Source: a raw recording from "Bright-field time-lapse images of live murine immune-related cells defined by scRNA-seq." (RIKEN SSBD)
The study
The depositors filmed single live mouse cells in bright field, then isolated each with an automated cell picker and profiled it by single-cell RNA sequencing, which gave its type. One set covers three cell lines (T cell, leukemia, hematopoietic progenitor), apparently imaged as a mixture (inferred from the file name); the other covers primary blood CD4+ T, CD8+ T and B cells.

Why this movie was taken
It is one recording of many in a collection pairing live appearance with sequencing-defined type; it was not chosen for any event. The cell was assigned to the T cell line. No treatment or control is recorded; medium, temperature and substrate are unknown. Greyscale transmitted light, Nikon Ti2-E, 20x objective, one focal plane; no fluorescent marker, and brightness depends on optical contrast and focus. 30 frames, 1 min apart, 0 to 29 min. The field is 32 x 32 µm, enlarged 4x from 100 x 100 px (0.08 µm per pixel as shown; true sampling 0.32 µm). The crop appears re-centred on the cell in each frame (inferred), so travel cannot be read, and other objects may shift because the crop moves. Anything else in view is unidentified.

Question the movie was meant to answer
What do the outline, surface and internal texture of a single cell of this type look like in bright field, and do they change over 29 min?

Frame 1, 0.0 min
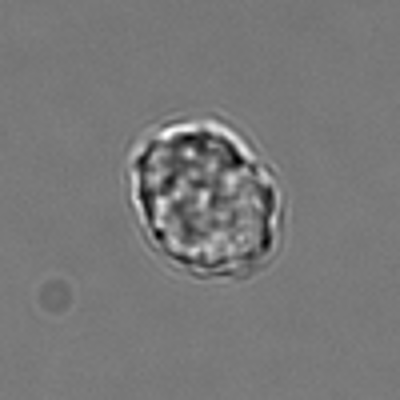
The system is a single cell of a mouse T cell line, a cycling relative of the blood T lymphocyte. T cells usually carry a large nucleus in a modest cytoplasm holding mitochondria, vesicles and other organelles. Under the plasma membrane, an actomyosin cortex holds the cell round against its internal pressure. Where the cortex contracts, or detaches from the membrane, the surface can dent, ruffle or bleb, often within a minute or so. Taking one frame per minute for 29 minutes therefore tests how stable the outline and interior are, before sequencing reports the cell's identity, though faster ruffling will be undersampled.

At the start the cell is compact, about 12 µm across, larger than the 6–8 µm typical of resting blood T cells and consistent with a growing line. Its boundary is sharp and continuous, suggesting an intact membrane, but it is not a smooth sphere: one flank is notched, separating two broad bulges, and a thin, pale fold or small bleb lies outside the edge at one end. The cortex is probably under uneven tension, with no clear leading edge or uropod. Coarse granularity fills the interior, probably organelles overlying the nucleus, whose border cannot be resolved without a label.

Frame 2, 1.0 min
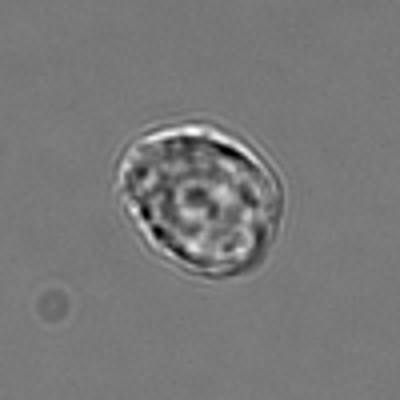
The cell has remade its outline within a minute: the notch between the two bulges is gone, and a smoother, slightly elongated oval replaces it. On that same flank the membrane now stands out as a thin, pale, nearly granule-free margin, up to about 2 µm wide, outside the organelle-rich body. Cytosol has probably filled a broad, shallow bleb or ruffle there faster than organelles could follow. Relaxation of a contracted patch of cortex, or local detachment of membrane from it, could do this, with actin polymerization a third possibility. The small fold at the end is no longer distinct, so it may have retracted or merged into the new contour.

The granules are also rearranged, with a dark spot inside a pale ring near the centre. Such a wholesale change could be organelle movement, but a loosely attached cell rolling, or a small focus shift, could also produce it and hide the notch. The boundary remains continuous, with no sign of rupture.

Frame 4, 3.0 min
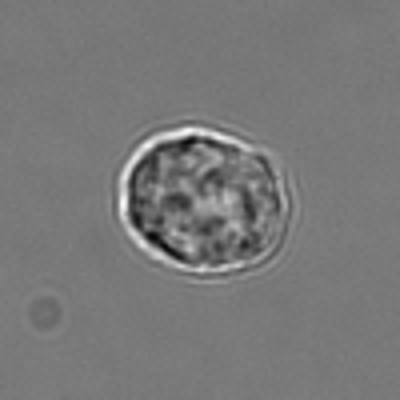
The flank that had swollen into a clear margin is being taken back into the cell body. At 2 min it formed a broad lobe, set off by shallow shoulders, with granular texture already reaching into it. By 3 min the texture extends almost to the edge, only a narrow pale strip remains on the lower part of that flank, and the outline is a rounder oval with one slight shoulder. Cytoplasm and organelles have probably flowed into the protrusion while a new actomyosin cortex formed beneath its membrane and smoothed the contour. In other systems blebs retract over 1–2 min [PMC4632591], but in Arp3-depleted T cells they expand in about 19 s and retract in about 32 s, and control T cells made lamellipodia without blebs [PMC7028084]. Recovery over about two minutes therefore does not favour a bleb over a ruffle, a slower lobe or rolling.

The interior is rearranged again, and the central ringed spot cannot be followed. The rim is now brighter and more even around the opposite side, which may exaggerate the outline slightly. The outline encloses roughly 6–9% more area than at 1 min. The cell may be flattening, spreading a thin margin or swelling; without its height, volume cannot be judged.

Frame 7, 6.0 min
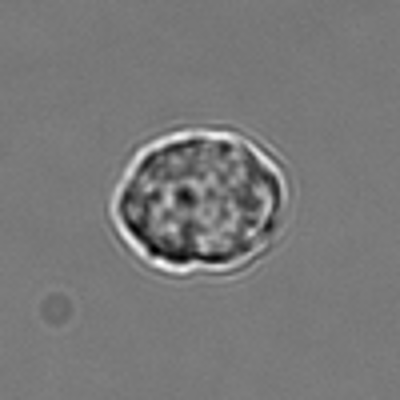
The cell keeps remaking its surface, and the flank that swelled earlier bulges again. By 5 min a smooth, nearly granule-free cap, roughly 2 µm deep, fills that side, probably cytosol pushed into a new bleb or broad ruffle ahead of the organelles. By 6 min the clear cap is gone, and a curved bright line lies just inside the edge. It could be a fold of membrane or the boundary between protrusion and cell body, though focus can create such a line. Return to the same side suggests locally weaker cortex or membrane attachment, or a site of repeated actin assembly.

The opposite end has meanwhile tapered to a blunt point, and a small notch has formed along the lower side, probably from uneven cortical contraction. This is not yet a stable front and uropod.

A dark spot near the cell centre stays recognisable from 4 to 6 min, perhaps a nucleolus or organelle cluster. Its persistence makes large-scale rolling less likely over this interval.

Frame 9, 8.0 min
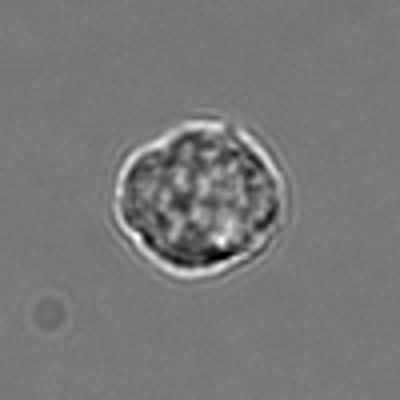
The cell has lost its taper and become rounder while its surface deformations move to new sites. At 7 min the tapered end carried a small cleft, but by 8 min it is broadly curved. The lower notch has also gone, replaced by a smooth bulge, while a shallow dent now separates two bulges on the upper side. Local cortical contractions are probably relaxing in one place and forming in another, with cytoplasm shifting between them, so no lasting front and rear is established.

The flank that bulged repeatedly was smoothly rounded by 7 min, without the inner bright line, consistent with its protrusion being reabsorbed. A narrow break in the rim on the upper side at 8 min is probably a fold seen edge-on. No material spills from it, and the interior stays granular, so rupture is unlikely.

The dark central spot cannot be followed past 6 min, so rolling or a focus change is again possible.

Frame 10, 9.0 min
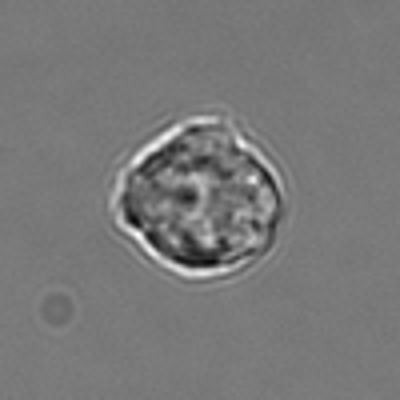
The cell is shifting its surface tension to new places again, without swelling or shrinking noticeably. The dent between the two upper bulges has been pulled out into a nearly straight edge, probably because the cortex there tightened or cytoplasm filled the hollow. At the left end, the membrane now protrudes as a pale, granule-poor margin about 1 µm deep, with a shallow concavity below it. This is probably a small bleb or ruffle beside a contracted patch of cortex. A low bulge also stands out at the lower right, set off by a slight notch.

The rim break seen at 8 min persists at about the same site but is now an inward step between two stretches of membrane. This favours a fold or local cortical pinch over rupture, as the interior remains granular and well contrasted.

A dark spot beside a pale arc stands out near the centre, where a fainter dark patch lay at 8 min. It may be one structure brought into sharper focus, though identity with the earlier spot is unproven.

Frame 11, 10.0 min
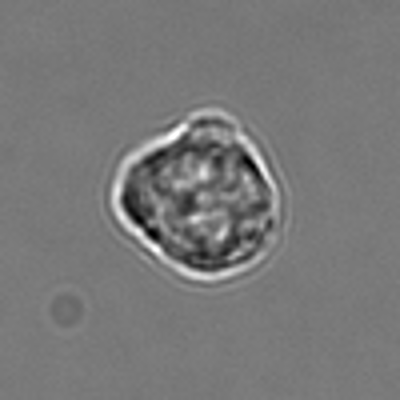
The cell has pushed out a well-defined dome at its upper end, about 4 µm wide and 1.5–2 µm high, with a sharp shoulder on each side. One shoulder lies close to the step seen at 9 min, suggesting that the step marked the edge of a weak or pinched patch of cortex. Internal pressure, raised by contraction elsewhere, probably drove cytoplasm through that patch as a bleb; the straighter flanks beside it fit such tension. The dome already holds some pale, mottled material, and a darker band crosses its base, perhaps the edge of the organelle-rich body or residual cortex. A broad actin-driven ruffle remains possible.

Meanwhile the pale margin and concavity at the left end have gone, leaving a smooth, rounded edge, and the lower-right notch has filled out. Surface activity has therefore moved again, with no obvious change in overall size.

A diffuse dark patch remains near the centre, which argues weakly against large-scale rolling, though much of the surrounding texture has changed.

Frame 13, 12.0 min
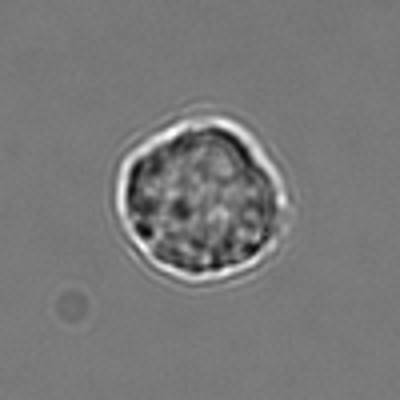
The cell has absorbed the upper dome and started a new, fainter protrusion elsewhere. By 11 min the dome's sharp shoulders and dark basal band are gone, leaving a blunt apex continuous with straight flanks; by 12 min the apex has flattened and the cell is rounder. Loss of the base within a minute, then slower flattening, fits a bleb that regrows a contractile cortex and merges with the body, though a collapsing ruffle could look similar. At 12 min the rim on the right is interrupted by a pale, granule-free bulge about 3 µm wide and 1 µm deep, probably fresh cytosol under membrane, or a fold. The interior keeps its contrast, so leakage is unlikely.

The central dark spot persists from 10 to 12 min, and a second one near the lower-left margin is distinct at 11 and 12 min. They stay similarly spaced, so little rolling occurred over that last minute, and the surface changes are more likely real cortical remodelling.

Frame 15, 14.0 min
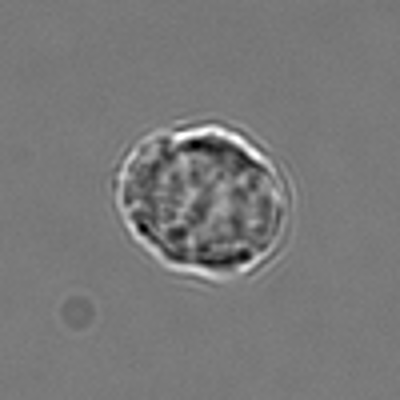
The cell takes in one protrusion, pinches its surface beside it, then swells on the opposite side. By 13 min the pale bulge on the right has become part of a rounded, granule-containing lobe with a continuous rim, as expected if organelles entered a bleb and cortex reformed beneath its membrane. A sharp cleft separates this lobe from the upper dome, probably marking a local band of actomyosin contraction, though a fold between two bulges is also possible.

By 14 min the cleft has opened into a nearly straight flank, and the upper-left side carries a broad, finely granular lobe under a thinner rim, with a step at one shoulder. Cytoplasm was probably pushed there as tension shifted, although focus may thin the rim.

The probable central dark spot moves nearly 2 µm toward the lower side while the marginal one stays almost in place, suggesting internal flow or partial rolling rather than simple in-plane rotation.

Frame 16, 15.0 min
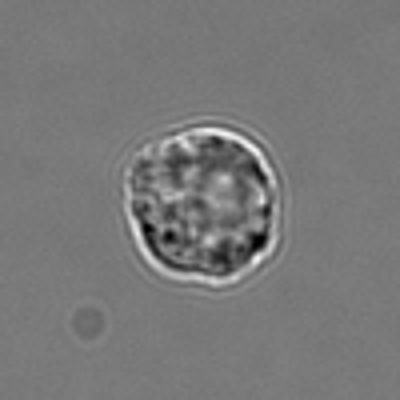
The cell is drawing in its upper-left lobe and rounding up, shortening by about 1 µm along its long axis while widening slightly across it. The lobe's sharp shoulder is gone and its granular contents now join the main body, as expected if a new contractile cortex pushed cytoplasm back. The membrane there is still thin and scalloped, so recovery may be incomplete, or small folds may remain. The displaced cytoplasm probably filled out the opposite flank, where the straight edge has become a smooth curve; the outline's total area is unchanged, as redistribution would predict. A small notch at the lower right suggests that local contraction has begun there.

The dark spot near the lower side and the marginal one beside it can both still be found, but the gap between them narrows from about 2.8 to 1.8 µm. Most of the other texture cannot be matched across this minute. Organelles have therefore moved relative to one another, by local flow or partial rolling, and the two spots alone cannot exclude rolling. A smoother, less granular area right of centre could overlie the nucleus, but no border can be traced. The more even rim may be partly focus.

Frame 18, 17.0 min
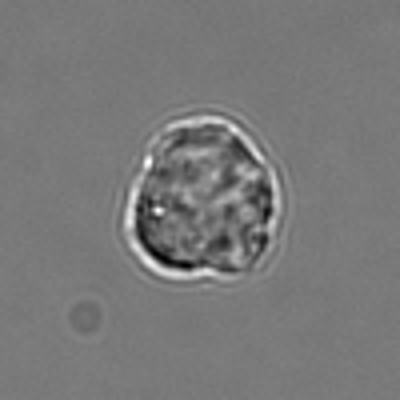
The cell first finishes rounding up, then remodels several stretches of its edge within about a minute without clearly lengthening. At 16 min it is nearly circular, with the lower-right notch filled by a low, thin-rimmed bulge. By 17 min it has a narrower upper dome above a step on the left and a straight right shoulder, while a notch indents the base and a smaller one the lower-right side. Its long and short axes still differ by only about 10%, so this is local reshaping rather than a whole-cell squeeze. Cortical actomyosin probably tightened at the indentations and let cytoplasm bulge between them. A granule-poor band under the dome's edge fits cytosol arriving ahead of organelles, though a broad ruffle could look similar.

The pair of dark spots at the lower left cannot be followed past 15 min, so those organelles have probably moved out of focus. A different dark spot, right of the midline near the lower side, stays almost in place from 16 to 17 min, which argues weakly against large-scale rolling over that minute. A bright dot appears near the left edge, where a dark granule lay at 16 min; it may be the same granule at a different height, or another refractile vesicle. The rim remains continuous, so the cell appears intact.

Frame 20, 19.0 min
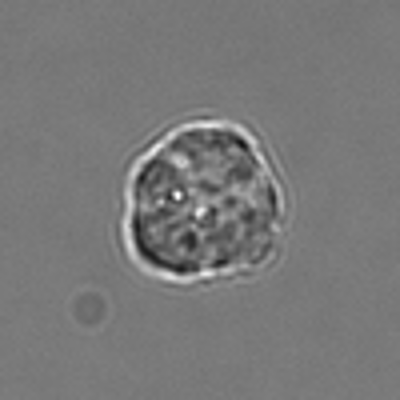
The cell breaks its upper surface into several small bulges, then smooths most of them away within a minute. At 18 min the single dome has become two bulges, with a stepped shoulder to the left and a broken, beaded rim on the right, while the basal notch has opened into a shallow curve. Cortical tension probably varied over only a few micrometres, letting cytoplasm bulge between tighter patches. By 19 min the two bulges have merged into one broad crown, its left side now straight, as expected if contractile cortex reformed. A new thin-rimmed bulge at the lower right and a shallow dent on the left show that activity has moved again.

The bright dot, probably a refractile vesicle or lipid droplet, moves about 2 µm inward and upward, while the lower dark spot moves about 2.5 µm leftward. Both could reflect clockwise turning, but they also draw closer together, so internal flow or partial rolling must contribute. A second bright dot near the centre may simply have entered focus.

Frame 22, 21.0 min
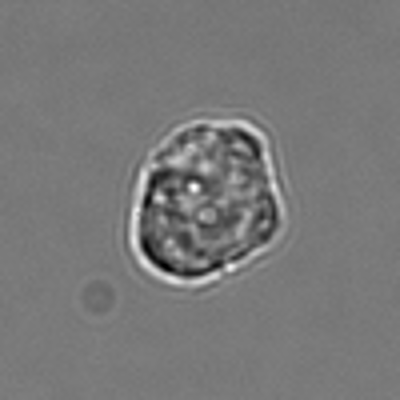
The cell retracts its lower-right bulge while pushing cytoplasm toward its upper end. By 20 min the thin-rimmed bulge is largely taken back, and by 21 min that side is a straight, oblique edge, probably because new cortex tightened beneath it. A bright bead and small rim interruption at its lower end fit a local pinch or fold, with no visible leakage.

Meanwhile the straight upper-left flank has become a thin-rimmed dome with a step at its base. At 20 min its base is pale and granule-poor; by 21 min more texture occupies the dome while the step persists, as expected if organelles followed cytosol into a broad bleb whose neck stayed contracted. A ruffle could look similar. The upper-right side also fills out, giving the cell a narrower top and broad base.

The bright dot moves about 1.5 µm inward while the lower dark spot barely shifts, favouring local flow over whole-cell turning. The second bright dot is replaced by a pale, ringed disc at nearly the same place, perhaps one vesicle changing focus.

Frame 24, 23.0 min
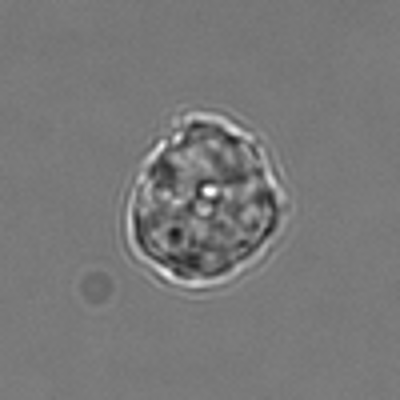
The cell recovers its upper-left bleb, then pinches the surface again farther up. By 22 min the step at the bleb's base is gone and the flank runs smoothly into a broad top, as expected if new cortex formed under the membrane and contracted. By 23 min a sharp notch with bright beads cuts in nearer the apex, leaving a narrower crown above it. Local actomyosin contraction or a membrane fold could break the rim this way. The interior keeps its contrast and nothing visibly spills out, so rupture is unlikely. A small, pale bump also appears on the right edge, perhaps a tiny bleb or ruffle, while the lower-right flank rounds out.

The bright dot, elongated or doubled at 22 min, and the pale disc persist, but their separation falls from about 2.6 to 1.5 µm. The lower dark spot shifts less than 1 µm. Unequal movement again favours local flow over rigid turning, although tilting could shorten the apparent gap. The disc's persistence suggests a discrete vesicle or droplet, not a passing focus effect.

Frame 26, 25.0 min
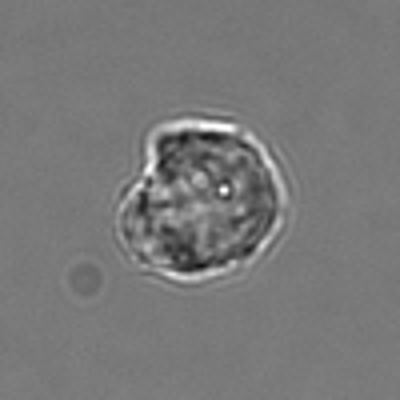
The cell releases the upper pinch, then tightens a new one lower on the left, driving cytoplasm sideways. By 24 min the beaded notch is gone and its flank is straight, supporting a reversible fold or pinch rather than rupture, while the crown has narrowed to a knob with a step on its right. By 25 min the knob has merged into a broad, flat top, and a concave waist on the left overhangs a thin-rimmed lobe. The cell shortens by about 1 µm and widens by a similar amount, so shape change explains this better than swelling. A dark band inside the lobe could mark its neck or residual cortex; the granules beyond it suggest organelles have already entered. A ruffle remains possible.

The bright dot and pale disc persist, their connecting line turning clockwise by roughly 100° and their separation growing to about 2 µm. Swirling cytoplasm or partial rolling could do this; the lower dark spot, which might have decided between them, can no longer be followed.

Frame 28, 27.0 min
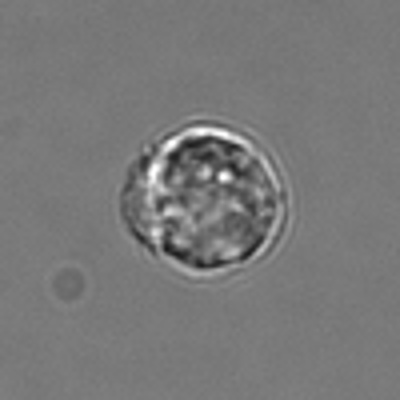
The cell draws in its outline, rounding up its organelle-rich body and leaving a thin, granule-poor protrusion on the left. The area enclosed by the outline falls by about a tenth from 25 min, nearly all of it by 26 min, so the cell is probably becoming taller or losing a thin margin; the faint left rim may exaggerate the drop, and volume cannot be judged. By 26 min the left waist is shallower, and the lobe below it is broad and granular with a faint, uneven rim. By 27 min the body is nearly round, and a finely textured crescent about 2.5 µm deep projects beyond a bright arc continuous with the upper rim. Contractile cortex along that arc has probably squeezed most organelles back into the body, while cytosol fills a bleb outside it. A new bleb replacing the old lobe is also possible, as is an actin-driven ruffle or a thin lobe lying at a different height. The arc makes the bright line at 6 min more likely to have been a similar body–protrusion boundary.

The bright dot and pale disc stay near the same place, with their separation falling to about 1.5 µm and little turning, so large-scale rolling is unlikely. Interior contrast is retained, so the cell appears intact.

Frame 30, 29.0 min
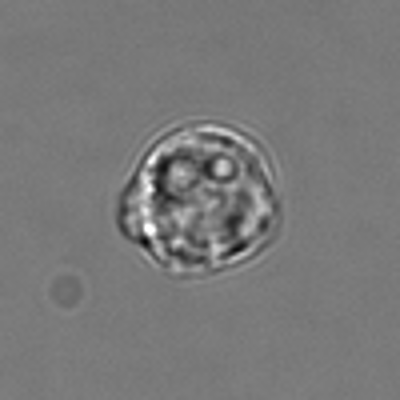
The cell takes in its left protrusion, bulges on the opposite side, then pushes out on the left again. By 28 min the crescent has merged into a smooth contour, leaving a short bright line just inside it, while a thin-rimmed bulge points to the lower right above a straight edge. By 29 min that bulge is blunter, and a left lobe about 5 µm wide lies beyond a beaded bright line, probably a contracted neck or fold. Reuse of this flank suggests weak cortex or local actin assembly, so a bleb or ruffle remains possible.

The bright dot and pale disc stay about 1.5 µm apart until 28 min. At 29 min the dot, shifted by less than 1 µm, has become a ringed disc, and a second ringed disc lies about 3.5 µm from it. This second body may be the pale disc after a sudden shift, or another vesicle coming into view, because a fainter pale patch already lay nearer that site. The change need not be growth: in another cell of this line, one such body alternates between bright dot, ringed disc and dark dot while the rim stays similar, as a vesicle or droplet changing height would.

Over 29 min the outline and texture change within single minutes. The projected area rises by roughly a fifth to 12 min and is back near its starting value by the end, but no lasting front forms and the cell appears intact.

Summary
This mouse T-line cell behaves like a pressurised body held by a contractile actomyosin cortex: where the cortex weakens or detaches, cytosol probably bulges out, and new cortex then draws it back. No label shows actin or myosin, so this mechanism is inferred. The cell began notched (0 min) and raised clear margins or caps on one flank at 1 and 5 min, each followed by granules or recovery. Bulges then moved around the surface: two upper bulges (8 min), a dome (10 min) absorbed by 12 min, and an upper-left lobe (14 min) drawn in by 16 min. Local pinches reshaped it at 17 min without clear lengthening, and it had a narrow top and broad base at 21 min. From 25 min, activity returned repeatedly to the left flank, ending in a lobe beyond a beaded line at 29 min. The cell stayed about 12–14 µm across, but its projected area was not constant: it rose by roughly a fifth by 12 min, eased back, and fell by about a tenth between 25 and 26 min to near its starting value. Rim brightness may exaggerate this, and without height it says nothing firm about volume. The cell formed no lasting front and showed no visible leakage or division.

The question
The movie answers this partly. The outline is a compact, irregular oval that changes clearly: notched at 0 min, multi-lobed at 8, stepped at 14, tapered at 21, and rounded with a side lobe at 29. The surface carries transient bulges, pinches and thin-rimmed margins, many remade within one or two minutes. The interior is coarsely granular throughout, but its pattern changes, and two ringed discs dominate by 29 min. Outline change is the firmest result; texture change is less certain because rolling and movement in depth also alter it. A small out-of-focus particle beside the cell keeps the same ring pattern throughout, so drift of the focal plane is a less likely cause, if that particle lies in the dish. Against it the cell wandered less than 4 µm and ended about 1 µm from its start, which gives no sign of sustained crawling. Blebs and ruffles, and the nucleus, cannot be resolved. Two other cells of this line moved their edges about as much per minute (roughly 0.4 µm) but had smoother outlines, and one of them held a steadier area, so this cell's small bulges and area change are not shared by all.

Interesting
1. Clear margins repeatedly precede granules (1–3, 5–6, 20–21 min). This could mean blebbing: cytosol enters first, then cortex regrows. Low to moderate confidence: in Arp3-depleted T cells blebs expand in about 19 s and retract in about 32 s, and control T cells did not bleb [PMC7028084], so one frame per minute would miss whole cycles and ruffles remain possible. Test by imaging F-actin and membrane every 1–2 s, with and without a myosin inhibitor.

2. Protrusion shows no fixed site. The left and upper-left side bulges at 14, 20–21 and 25–29 min, but the right and lower right do so at 1, 5, 12, 16, 19 and 28 min, and the edge moves by similar amounts per minute in every direction. Local cortical weakness may therefore wander, with no stable polarity. Moderate confidence, because rolling may bring different surface into view. Test by tracking a surface mark alongside ezrin or myosin, and compare many cells.

3. A bright dot (from 17 min) and a pale disc (from about 21 min) are the clearest internal bodies, and two ringed discs roughly 2 µm wide are seen at 29 min; whether the second is the same pale disc is unproven. They could be vacuoles, lipid droplets or macropinosomes. That they are discrete bodies is fairly likely; growth is doubtful, since a similar body in another cell of this line alternates between dot, ringed disc and dark spot, as a change of height would produce. Test with z-stacks, neutral-lipid and lysosome dyes, and fluorescent dextran.

